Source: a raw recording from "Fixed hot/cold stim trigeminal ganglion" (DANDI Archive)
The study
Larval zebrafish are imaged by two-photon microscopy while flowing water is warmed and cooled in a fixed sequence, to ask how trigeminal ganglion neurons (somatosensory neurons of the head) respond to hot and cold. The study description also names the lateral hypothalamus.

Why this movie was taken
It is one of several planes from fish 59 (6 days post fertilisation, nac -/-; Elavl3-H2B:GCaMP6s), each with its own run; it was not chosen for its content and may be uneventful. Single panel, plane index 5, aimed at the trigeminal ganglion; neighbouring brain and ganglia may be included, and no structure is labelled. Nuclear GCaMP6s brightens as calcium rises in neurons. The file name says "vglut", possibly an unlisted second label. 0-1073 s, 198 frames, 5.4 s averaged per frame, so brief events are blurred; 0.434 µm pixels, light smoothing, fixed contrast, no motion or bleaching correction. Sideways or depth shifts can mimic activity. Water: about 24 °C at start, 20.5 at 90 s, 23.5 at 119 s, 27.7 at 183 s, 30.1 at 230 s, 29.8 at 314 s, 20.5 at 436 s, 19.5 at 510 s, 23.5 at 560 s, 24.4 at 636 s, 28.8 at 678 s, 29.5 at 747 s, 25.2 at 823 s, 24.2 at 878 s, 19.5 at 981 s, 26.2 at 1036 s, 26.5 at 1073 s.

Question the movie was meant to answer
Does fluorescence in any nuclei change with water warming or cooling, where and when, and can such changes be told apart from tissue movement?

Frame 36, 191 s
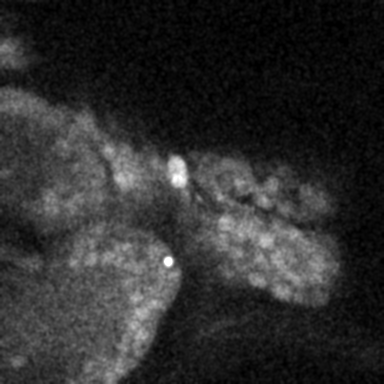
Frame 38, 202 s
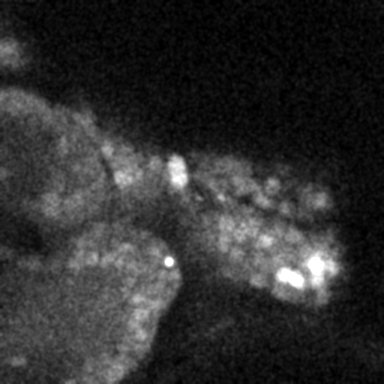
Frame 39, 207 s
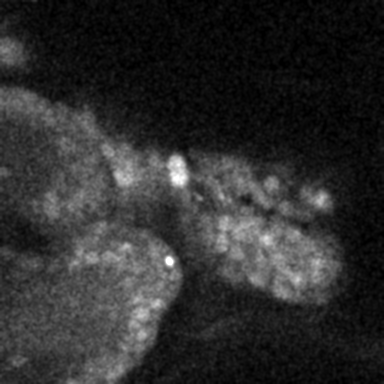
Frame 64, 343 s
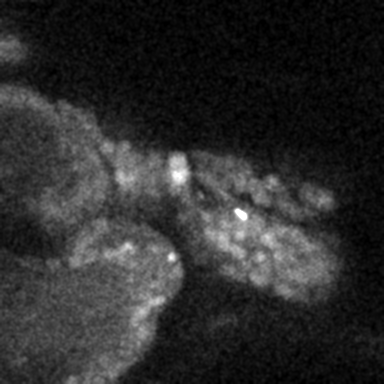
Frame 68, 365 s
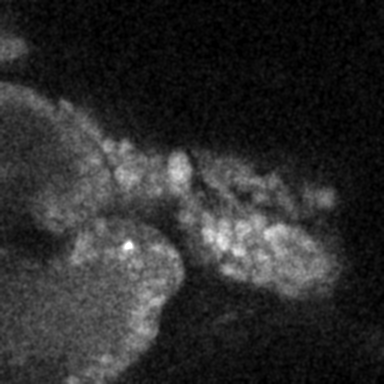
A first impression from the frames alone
A small far-end group bursts in both warm periods while the rest of the ganglion stays quiet. Seen: these nuclei flare at about 174, 202, 251, 300-305, 670-692 and 757 s, and the patch alone at 1051 s. All flares fall in water above about 25.5 °C, and the surrounding nuclei, bridging pair and brain-edge body hold their places. The group is quiet at 545-648 s, at a similar depth in about 24 °C water. Established: heat-gated channels in skin endings can drive trigeminal somata. Inference: this is a sparse group that responds to harmless warmth and is clustered in one part of the ganglion.

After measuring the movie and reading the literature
Head sensory neurons burst together in warm water
In three zebrafish larvae, a group of nuclei mainly at the far end of the head's sensory ganglion brightened within the same 5-second frame in repeated bursts, 58 of 68 of them in warm water and often during a tiny tissue jerk, but whether warmth, movement or both drives them is untested.

The trigeminal ganglion carries touch, temperature and pain from the head. What could not be tested comes first: there is no tail tracking, paralysed fish, touch stimulus or full-rate timing, so the cause of these bursts is open.

In this larva, a tight group of nuclei at the ganglion end farthest from the brain brightens together, usually for one 5.4 s frame. It does so eight times strongly, all at 27-30 °C, with a patch-only flare at 1051 s. A near-brain box joins none of the eight. Depth-matched cool frames show none (28 frames). Averaging 13 raw frames could make spikes seconds apart look simultaneous, but could not make only these nuclei double in brightness. The first reader's observation stands, except that some other nuclei are active at their own times.

The pattern repeats in all five other movies opened. With far-end boxes fixed by anatomy, 58 of 68 bursts across six recordings and three fish fall at 25.5 °C or above, where about 28 would be expected by chance. This movie alone would not prove it (p 0.035-0.066). Ten of 68 are cooler, five of those at 19.8-24.6 °C, so warm-only is wrong. In depth-matched cool frames there are 3 bursts in 208 frames, against 58 in 486 warm frames.

These cells do not behave like a steady thermometer. They fall silent for tens of seconds at constant 30 °C, then burst again. Between 25 and 28.5 °C they burst in 17 of 91 warming frames but 1 of 128 cooling frames, and 1 of 49 after depth matching. Bursts also favour frames with tiny jerks of brain tissue: in warm water 46 of 221 top-tertile jerk frames, against 2 of 110 lowest-tertile frames.

Several results limit that movement link. Jerk is also raised in neighbouring frames, which suggests a restless warm state. Most jerks carry no burst (175 of 221 warm, 170 of 176 cool). The two largest motion frames of this movie have none, plane 4 alone is not significant, and an earlier motion measure was weak. Jerks are only 0.04-0.10 µm.

I favour a warmth-dependent volley linked to movement (about 50%) over a direct warm or nociceptor response (about 33%). Far-end confinement is firm in fish 59 (near-brain cells join 1 of 51 events), weaker in fish 48 (3 of 10).

No source paper was found. The nearest opened paper, PMC10423815, reports strong unexplained spontaneous trigeminal transients in larval zebrafish, without temperature, synchrony or regional grouping in the passages read. Key heat-response papers could not be opened, so novelty is provisional. Tail tracking at full frame rate, paralysis, and touch in cool and warm water would decide it.

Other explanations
1. Direct sparse warm response (first reader), including a heat nociceptor, about 33%. For: 58 of 68 warm; in depth-matched cool frames 3 events in 208, against 58 in 486 warm frames; most cool jerks recruit nothing. Against: silence between bursts at constant 30 °C; almost silent on cooling through 25-28.5 °C (1 of 128 frames); five bursts at 19.8-24.6 °C; jerk link.
2. Intrinsic spontaneous synchronous firing whose rate rises with temperature, about 12%. For: spontaneous trigeminal peaks are reported (PMC10423815). Against: jerk link; those passages describe no synchrony or temperature effect.
3. Movement, focus or processing artefact, about 5%. Projection: none, one plane. Averaging: 13 raw frames per frame can make spikes seconds apart look simultaneous, so 'together' means within 5.4 s; it cannot create a doubling confined to the same nuclei. Excerpting: the run is essentially complete (2,574 of 2,576 raw frames). Contrast saturation only hides peak size. Jerks are about 0.04-0.10 µm, too small to double nuclear brightness while neighbours stay unchanged.

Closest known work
Nearest opened: PMC10423815 (passages). Same: calcium imaging of larval zebrafish trigeminal somata; two functional touch subtypes; 'strong spontaneous calcium transients' of unclear source in many trigeminal recordings. Differs: no water-temperature stimulus in the passages read, no cluster bursting together, and no anatomical mapping of their types. What would remain new: a far-end group bursting within the same frame, mostly in warm water, with a jerk link.
PMC12222022 (passages). Same: trigeminal imaging of heat and mechanical responses; TRPV1 mediates almost all responses to innocuous warming. Differs: mouse; gentle touch and heat segregate, though C-nociceptors respond to heat and noxious force.
PMC5499942 (search abstract only). Same: mechanosensory feedback in zebrafish swimming. Differs: spinal, no temperature.
Recalled leads, not tests: imaging of heat-evoked swimming and TRPV1-dependent heat-induced locomotion in larval zebrafish. Two guessed ids, PMC6078804 and PMC3736312, could not be opened, so heat-responsive zebrafish trigeminal neurons may well already be in print.

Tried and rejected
- Shift or focus artefact: rejected.
- Single-movie temperature test: too weak; pooled over six recordings instead.
- First event detector chose its mask from the event trace, and masks were scattered in plane 0, fish 48 and fish 42 (62 of 70 warm). Replaced by fixed anatomical boxes: 58 of 68.
- Strict 25.5 °C threshold: rejected, ten exceptions in four movies. The plane 2 events at 408 s (23.0 °C, z 9.9) and 964 s (19.8 °C, z 8.7) are weak, and other cells are active at 964 s.
- Motion as sufficient cause: rejected.
- Far-end confinement as universal: narrowed, since near-brain cells join 3 of 10 fish 48 events, and upper-lobe cells join at 800 s in plane 0.
- Image sharpness: no consistent loss at events; it drops only in fish 42 (p 0.006).
- Decay time: not estimable at 5.4 s per frame.

